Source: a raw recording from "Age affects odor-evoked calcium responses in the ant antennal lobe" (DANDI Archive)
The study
The authors image calcium in the antennal lobe of living clonal raider ants (Ooceraea biroi) given one of five general odorants, one of two alarm pheromones or paraffin oil solvent, to ask whether odour coding differs between young, nurse-like ants (about two weeks old) and older, forager-like ants (about two months old).

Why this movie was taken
It is one of many recordings across ants, ages and odours, not chosen for what it shows. An 18-day-old clonal line B worker receives the general odorant ethanol (48% v/v in paraffin oil), triggered from 2.4 to 7.4 s. Orco-positive olfactory sensory neurons express GCaMP6s (brighter when calcium rises); their axons end in the glomeruli. Two-photon, right antennal lobe, up lateral, right anterior. Top row: mean of 4 planes 25-70 µm deep; bottom: 85-130 µm. Left: fluorescence; right: dF/F against the first 3 volumes (dark grey no change, brighter a rise, black a fall). 40 volumes, 1.21 s apart, 0-47.18 s; 0.385 µm per pixel. Only 8 of 33 planes are used, so some glomeruli are missed. Aligned in x and y only: depth shifts can cause flicker or mottling, and bleaching slow dimming.

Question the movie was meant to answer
Does calcium change in the antennal lobe around the ethanol stimulus and, if so, where, when and for how long?

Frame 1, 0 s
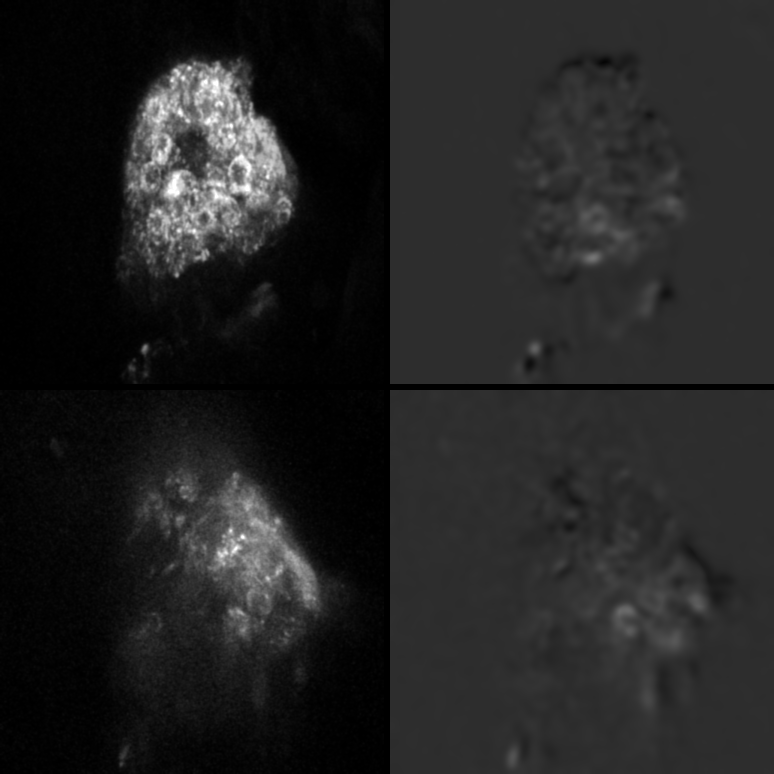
The antennal lobe is the ant's first olfactory relay. Odorants bind receptors on sensory neurons in the antenna, each receptor working with the co-receptor Orco as an ion channel. The resulting spikes travel down the axons and open calcium channels at their terminals, releasing transmitter onto projection neurons and local interneurons. In insects generally, neurons sharing a receptor converge on one glomerulus, so an odour's identity can be read from which glomeruli are active. Clonal raider ants have about 500 glomeruli. GCaMP6s here reports only the sensory input, not the lobe's output.

The superficial planes show these axons packed into many small glomeruli, several with labelled rims around dimmer cores, as expected if terminals concentrate in the outer shell. The dark gap probably holds tissue lacking Orco axons. Deeper, the labelling is sparser and dimmer, partly through light scattering.

Ethanol is still 2.4 s away, so the lobe is at rest: the bright terminals reflect reporter level and resting calcium, not an odour response. A few medial glomeruli, including a ring in the deep planes, sit slightly above baseline. This could be spontaneous activity, but the paired bright and dark edges nearby favour slight tissue movement. The test is whether specific glomeruli now rise above this noise.

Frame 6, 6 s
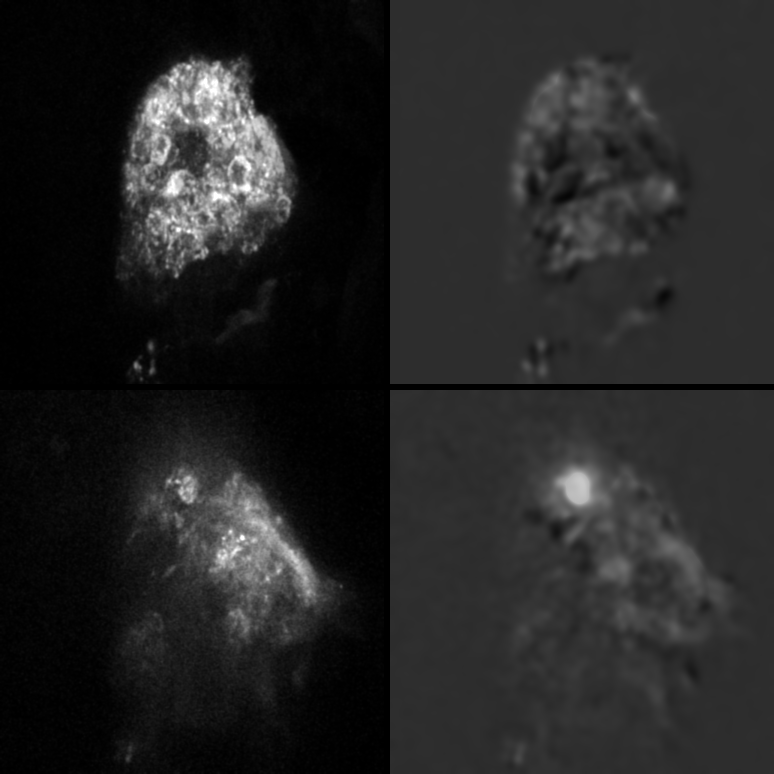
The sensory neurons serving one deep glomerulus, or a tight cluster, at the lateral-posterior edge of the lobe are now responding strongly, most likely to ethanol. GCaMP6s there is only about 20% above rest at 3.6 s, near the surrounding flicker, then jumps to about 80% by 4.8 s and passes 100% at 6 s with the odour still on. The same structure brightens in place in the raw fluorescence, so calcium entry into spiking terminals explains it better than movement. The one-to-two-second lag probably combines odour travel to the antenna, receptor activation and the indicator's rise time.

A weaker rise in the central deep glomeruli has lasted since 3.6 s and reaches about 25% by 6 s, so it could be a second, smaller input. In the superficial planes most glomeruli show mixed rises and falls, but the lateral group begins to rise together, by about 13% on average at 6 s, which may be another weak input. The tissue has probably also shifted slightly in depth: the medial ring seen at 0 s has faded from the raw planes, supporting the earlier movement reading. So far, ethanol strongly recruits one site among the sampled glomeruli, with others perhaps following.

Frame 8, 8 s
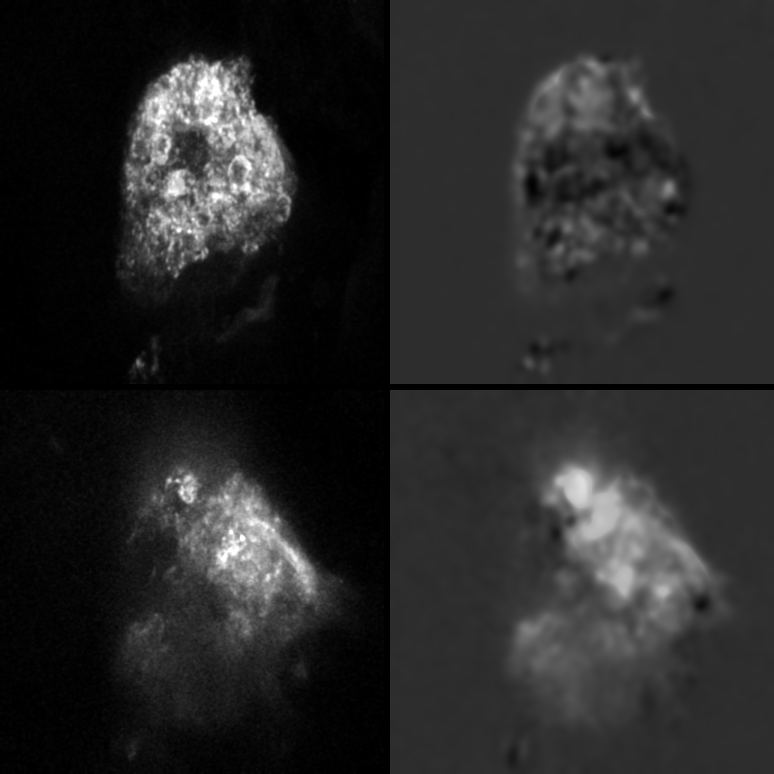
Ethanol now seems to drive input from more sensory neuron classes, while the first responder, the lateral-posterior glomerulus, reaches its peak at about 8.5 s, roughly 150% above rest. Beside it, toward the centre, GCaMP6s begins to rise at about 6 s and becomes a second strong focus, about 95% above rest, by 8.5 s. The central deep glomeruli climb from about 25% to 80% over the same two volumes, so the weak early rise now looks like a real second input. Receptors less sensitive to ethanol might be recruited later as odour builds up at the antenna.

The superficial lobe joins in: its lateral glomeruli and a spot on the anterior-lateral edge brighten by about 30-45%, together with the deep foci. Another ethanol recording from this ant shows the same group rising at the same time, so a weak sensory response is likelier than movement.

The trigger ended at 7.4 s, so the persistent signal probably combines leftover odour, continued firing and the indicator's slow decay. A diffuse medial-posterior zone also brightens in step with the central glomeruli, perhaps as out-of-focus light from active terminals. Some depth movement accompanies this, since a medial ring blurs in the raw planes and the central superficial glomeruli are mottled, but it does not account for so broad a rise.

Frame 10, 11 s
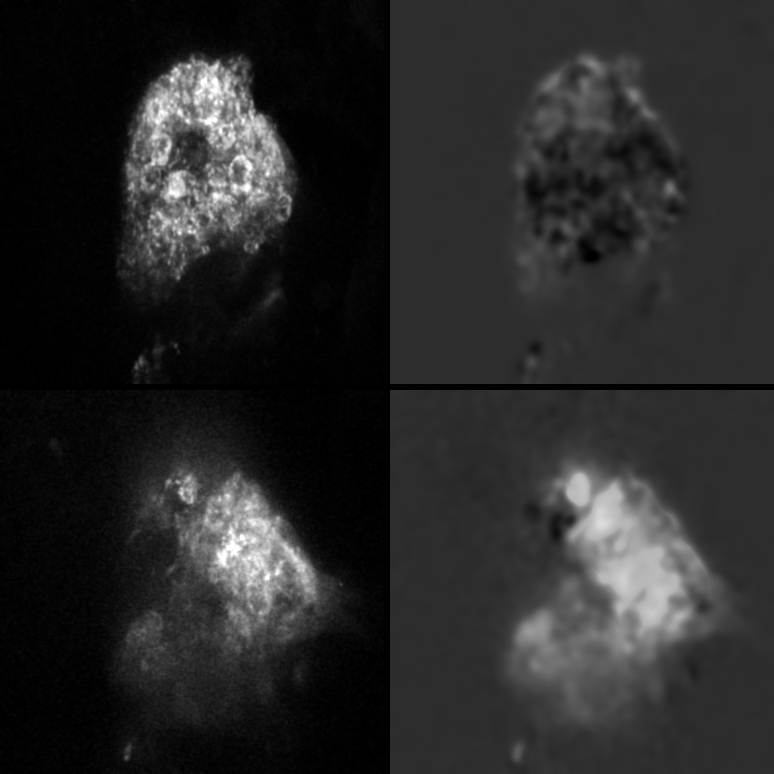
The deep lobe's response is still spreading after the trigger ended, as if slower or less sensitive sensory neurons continue to be recruited by lingering odour. The second focus and central deep glomeruli climb to about 140% and 115% above rest by 10.9 s and merge with patches on their anterior-medial side, so the deep labelled tissue as a whole is about 60% brighter than before ethanol. Fixed landmarks, including the brightest central terminals, the streak along the anterior-lateral edge and the first glomerulus, stay recognisable while the tissue between them fills in, which favours calcium entry over a change of tissue. Another ethanol recording from this ant shows a similar, weaker spread at this time.

The first lateral-posterior glomerulus has begun to recover: its signal slips from about 150% to 100% by 10.9 s, though part of this drop may be flicker. With less odour reaching the receptors, pumps and exchangers in the terminals should clear calcium, with GCaMP6s lagging. The lateral superficial glomeruli also decline from their 8.5 s peak.

Small depth movement is superimposed: the anterior-lateral streak softens, and a thin process beyond the superficial lobe's medial edge fades. The dark central superficial mottling is therefore poor evidence of inhibition, and exact counts of responding glomeruli are unsafe.

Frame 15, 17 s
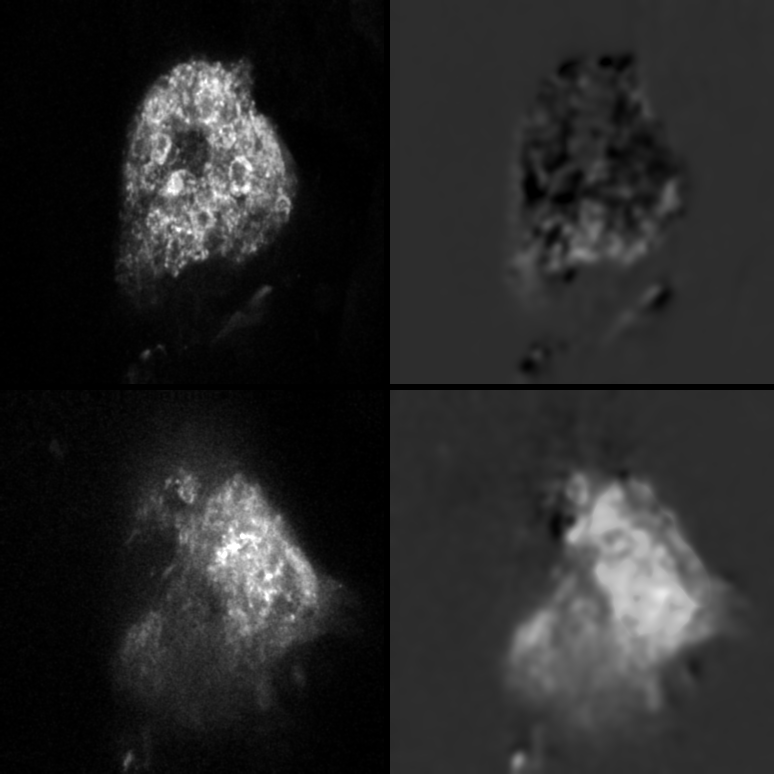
The sensory neurons of the first lateral-posterior glomerulus are clearing their calcium, as expected once ethanol leaves their receptors. After a brief rebound at 12 s, GCaMP6s there falls gradually from about 115% above rest to about 90% at 14.5 s and 40% at 17 s, where the signal looks like a faint ring, roughly 10 s after the trigger ended. The glomerulus dims in place in the raw planes, which supports a true recovery, although a small shift could have exaggerated the last drop.

The second wave runs later. The second focus and the central glomeruli fuse into one plateau that peaks at about 12 s, when the deep labelled tissue is some 75% brighter than at rest, and then ebbs to about 55% by 17 s as it becomes patchy. The second focus has already lost a third of its rise, while the anterior-medial part remains near its peak. Longer firing to residual odour or slower calcium clearance could explain these differences. The plateau's smooth growth and fall makes calcium its main cause, with tissue shifts adding texture.

The lateral superficial glomeruli return to baseline by about 13-15 s, completing their weaker response. By 17 s that lateral edge darkens while the medial edge brightens, more like a tilt than selective input.

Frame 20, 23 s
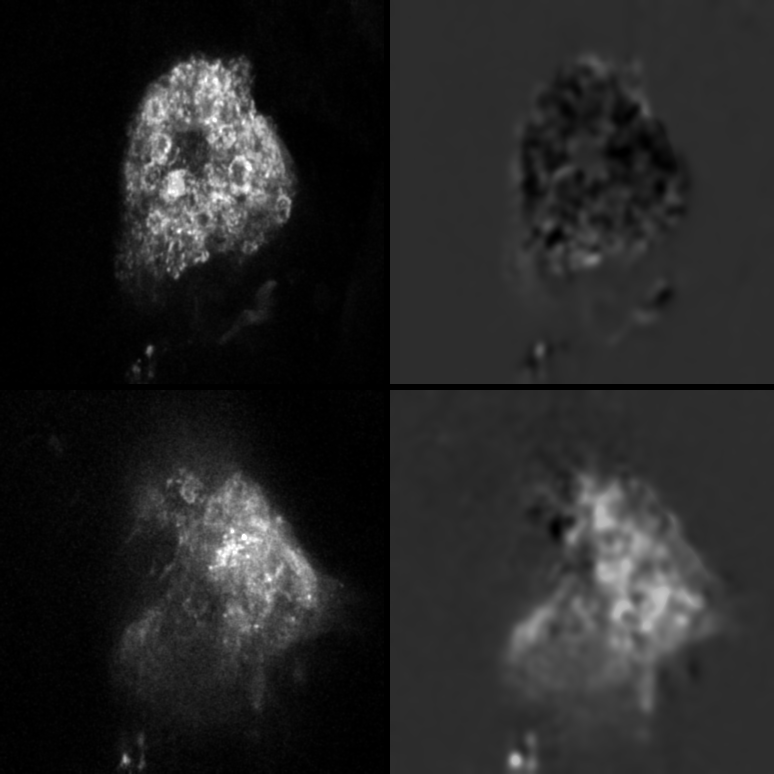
The first lateral-posterior glomerulus is approaching resting calcium but is not quite there: its signal holds near 50% at 18-19 s, then drops to about 25% at 21-23 s, about 14-16 s after the trigger ended, as its ring in the dF/F planes breaks up. Its labelled ring remains in the raw planes, so the terminals are still in view and the lost signal fits calcium clearance. A dark neighbour shows the tissue has not fully returned to its starting position.

The rest of the deep lobe is recovering too, more slowly. Its mean signal falls from about 50% to 35% above rest over this interval, with the second focus still near 65% at 23 s, as expected if terminals clear calcium after prolonged input. It dips at 21 s and partly rebounds at 22 s, with holes appearing between bright spots; these brief, shared reversals suggest small movements riding on the decay.

Superficial glomeruli now darken almost throughout, with the medial brightening shrinking and the dark lateral edge less distinct by 18 s, so the tilt I inferred at 17 s was at most brief. Bleaching plus a small depth offset explains this better than widespread silencing of sensory input.

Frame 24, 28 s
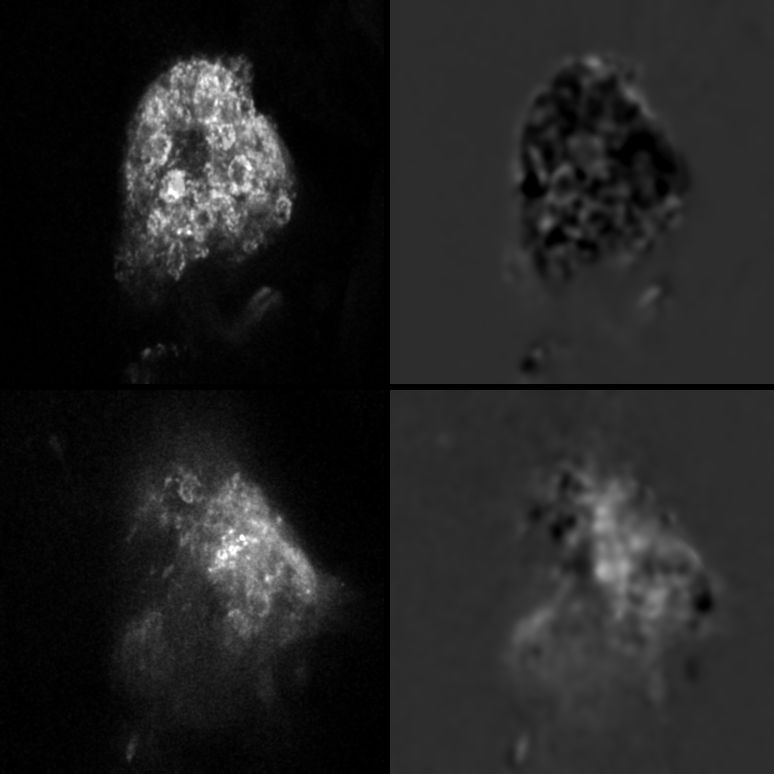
The deep terminals are drifting toward lower calcium, but unevenly, about 21 s after the trigger ended. The anterior-medial part of the plateau fades most, from about 70% to 30% above rest, whereas a central strip, including the approximate site of the second focus, stays near 45-50%. This continues the decay under way since 12 s, so slow clearance or lingering ethanol probably sustains the strip, although a lasting depth offset could add to it. The first lateral-posterior glomerulus falls to within about 10-15% of rest by 24 s and does not rebound while its labelled ring stays in view, strengthening the case for real recovery there.

Movement is still active: a medial streak and the deep texture seen at 23 s fade, return at 27 s and fade again, as if the tissue were moving between positions, perhaps from muscle or body-fluid pumping in the living ant. The anterior corner falls below baseline, and the process beyond the superficial lobe changes shape. The medial-posterior zone dims along with the central strip, as it rose with it, which fits light from the same active terminals. Superficial glomeruli remain dark, with no focal input.

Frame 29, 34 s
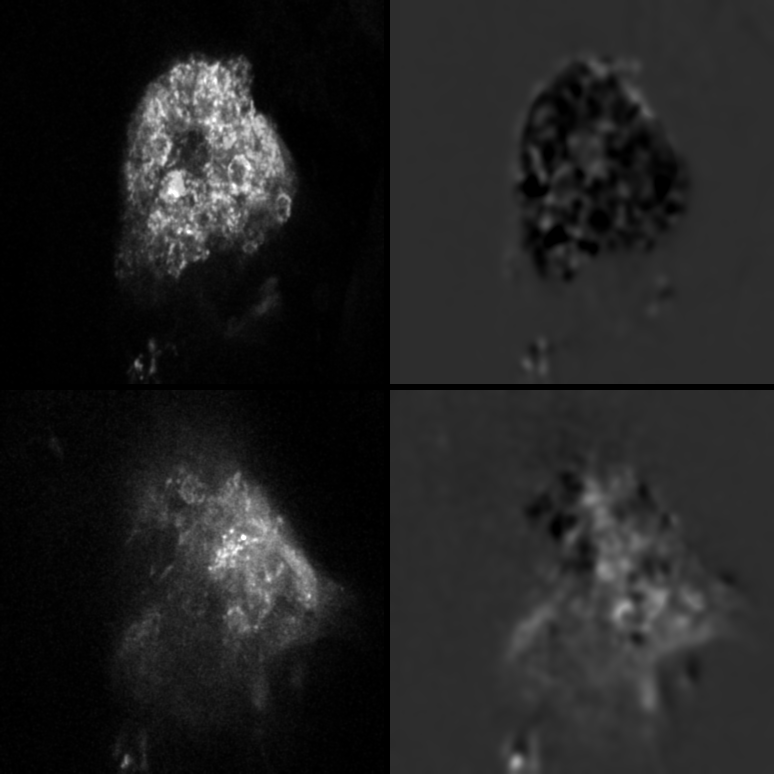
The central deep terminals continue to lose the raised calcium signal left after ethanol, now about 27 s past the trigger's end. The strip that includes the approximate second focus holds near 35-40% until about 31 s, then dims to about 25% and fragments by 33-34 s. The deep lobe as a whole is only about 10% above rest, the tail of the decline that began at 12 s. Slow calcium clearance explains that trend, but the strip's last step coincides with changing anatomy and is less certain.

The lobe is probably shifting again in depth. By 34 s small glomerular rings emerge in the anterior-medial deep planes, bright rims beside dark patches, and the raw fluorescence shows outlines sharpening there too. The dark anterior corner fills in, while several superficial rings blur and the process beyond their medial edge fades. New sensory input to those anterior-medial glomeruli is possible, but less likely than terminals moving into view.

The first lateral-posterior glomerulus stays at baseline with no rebound, though its labelled ring blurs at 34 s, so its signal is less trustworthy than before. Superficial glomeruli stay mostly dark, and a brief medial brightening at 29 s does not last.

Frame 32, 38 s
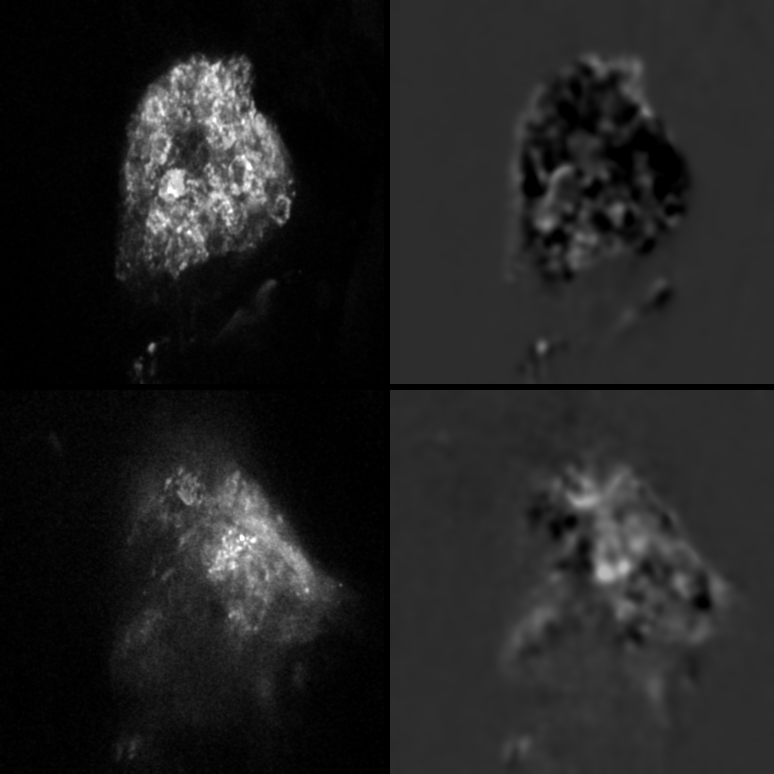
The lobe probably shifts between depth positions again, now about 30 s after the trigger ended, so the new bright spots are weak evidence for renewed sensory firing. The pattern holds until about 35 s, then changes across the deep lobe within one volume: the small anterior-medial rings fade, while two central spots and a lateral crescent brighten together and persist to 38 s. Fading so soon, the rings fit my reading that terminals had slid into view.

The central spots border the brightest cluster of terminals and lie beside a dark patch, as displaced tissue would produce. Spontaneous input cannot be excluded. The crescent lies at or beside the first lateral-posterior glomerulus, whose labelled ring sharpens again; movement of its rim is likelier than a second ethanol response, but its return to baseline looks less clean than I described.

Superficial glomeruli stay mostly dark, with a posterior patch brightening as the process beyond their medial edge narrows and lengthens, again suggesting movement.

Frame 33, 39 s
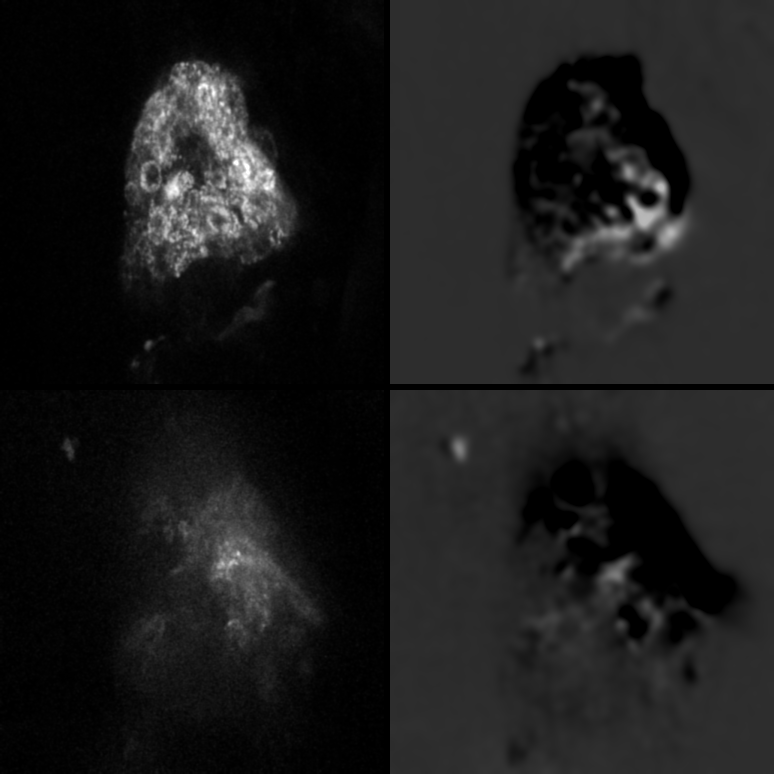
The whole antennal lobe abruptly moves relative to the imaging planes within one volume, about 32 s after the trigger ended. This is probably a muscle contraction or a surge of body fluid in the living ant, not a change in sensory firing. The deep lobe falls far below baseline along its anterior-lateral side as the raw terminals there dim and lose texture. The superficial lobe narrows laterally, one labelled ring appears at its posterior edge and another disappears from its anterior edge. Silenced axons would dim, but would not swap one set of glomeruli for another.

The bright band along the superficial anterior-medial edge is therefore probably terminals brought into view, rather than new input. The first lateral-posterior glomerulus loses its ring, so its darkness cannot be read as low calcium, and its recovery can no longer be followed. The lateral crescent vanishes and the paired central spots give way to one patch, which fits movement but cannot exclude activity. The central terminal cluster remains recognisable, though dimmer.

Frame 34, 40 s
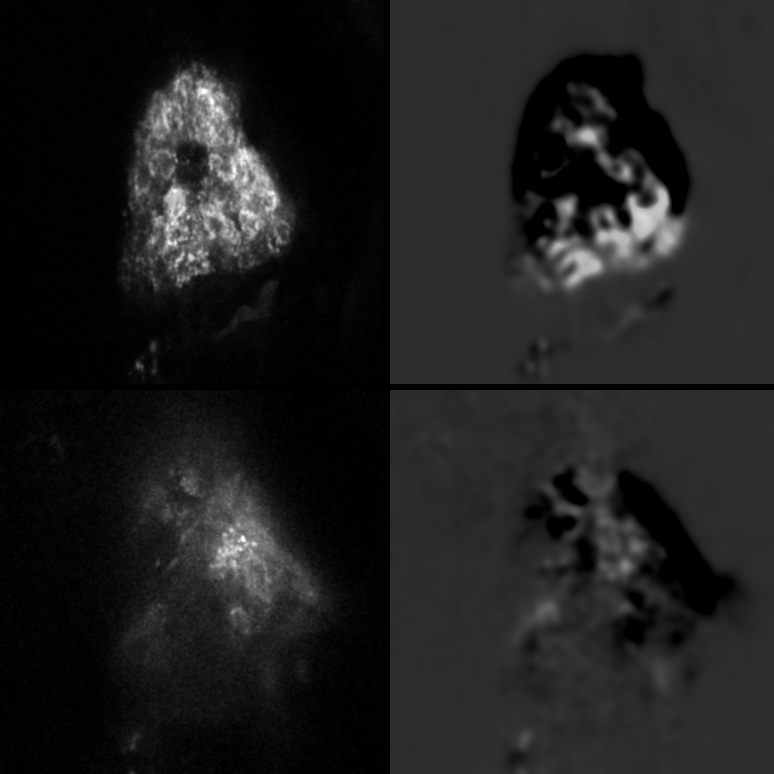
The lobe is still far from its baseline position about 33 s after the trigger ended, and its superficial part is now displaced even more than at 39 s, so this was not a single-volume twitch. The deep planes have begun to recover: the large dark area at the lateral end partly fills in as raw labelling returns there, while the anterior-lateral edge stays far below baseline. The central terminals resolve into sharper puncta, and a small labelled ring medial to them becomes clearer. An isolated spot beyond the lobe's posterior-lateral side vanishes, as expected if structures are crossing the planes.

The superficial lobe narrows further, its lateral third loses nearly half its labelling, and the medial band strengthens and spreads posteriorly, while the sharp posterior ring gives way to a different outline. This simultaneous exchange of glomeruli favours newly exposed terminals over late ethanol input, though some firing could be hidden. The delay between deep and superficial shifts fits a lobe tilting or rebounding over more than a second. A labelled structure reappears near the first lateral-posterior glomerulus, but its identity is uncertain, so that glomerulus's calcium remains unreadable.

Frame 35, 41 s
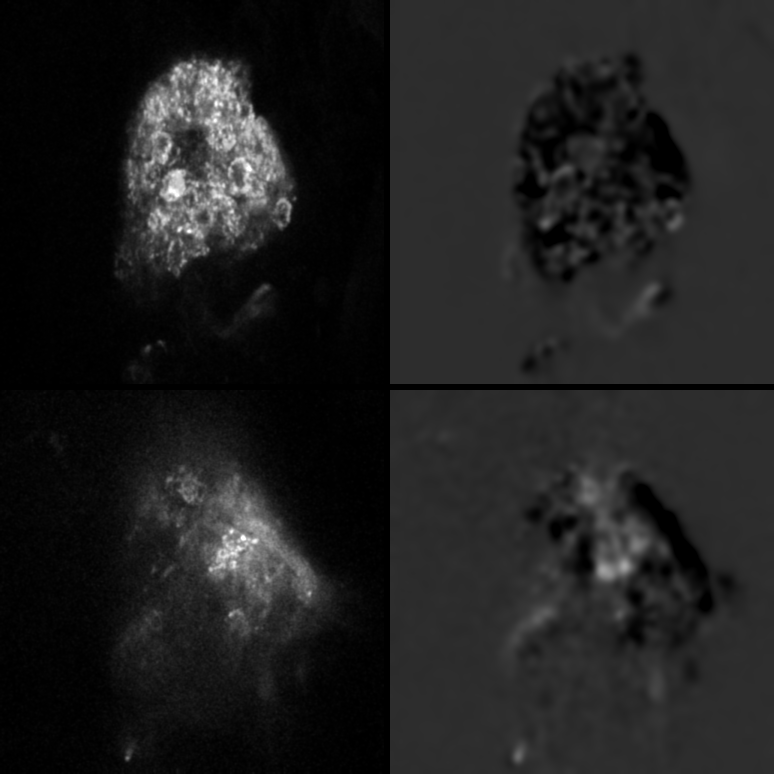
The antennal lobe springs most of the way back towards its resting position about 34 s after the trigger ended, so the excursion that began at 39 s was brief and largely reversible. In the superficial lobe, the bright medial band and the broad lateral darkness collapse together within one volume, while labelled glomerular rings sharpen, including one at the anterior-medial edge, and the process beyond the medial edge regains its shape. This joint reversal strongly supports movement over a burst of late sensory input. What remains is a mottled, mostly sub-baseline signal, consistent with bleaching plus a small residual offset.

The deep lobe realigns less completely: its dark anterior-lateral edge narrows but persists. The central terminals rise above baseline again, but they are the brightest labelled cluster there, so a small shift or spontaneous firing could explain this. A labelled ring sharpens at or near the first lateral-posterior glomerulus without a strong dF/F rise, giving tentative support to its earlier recovery.

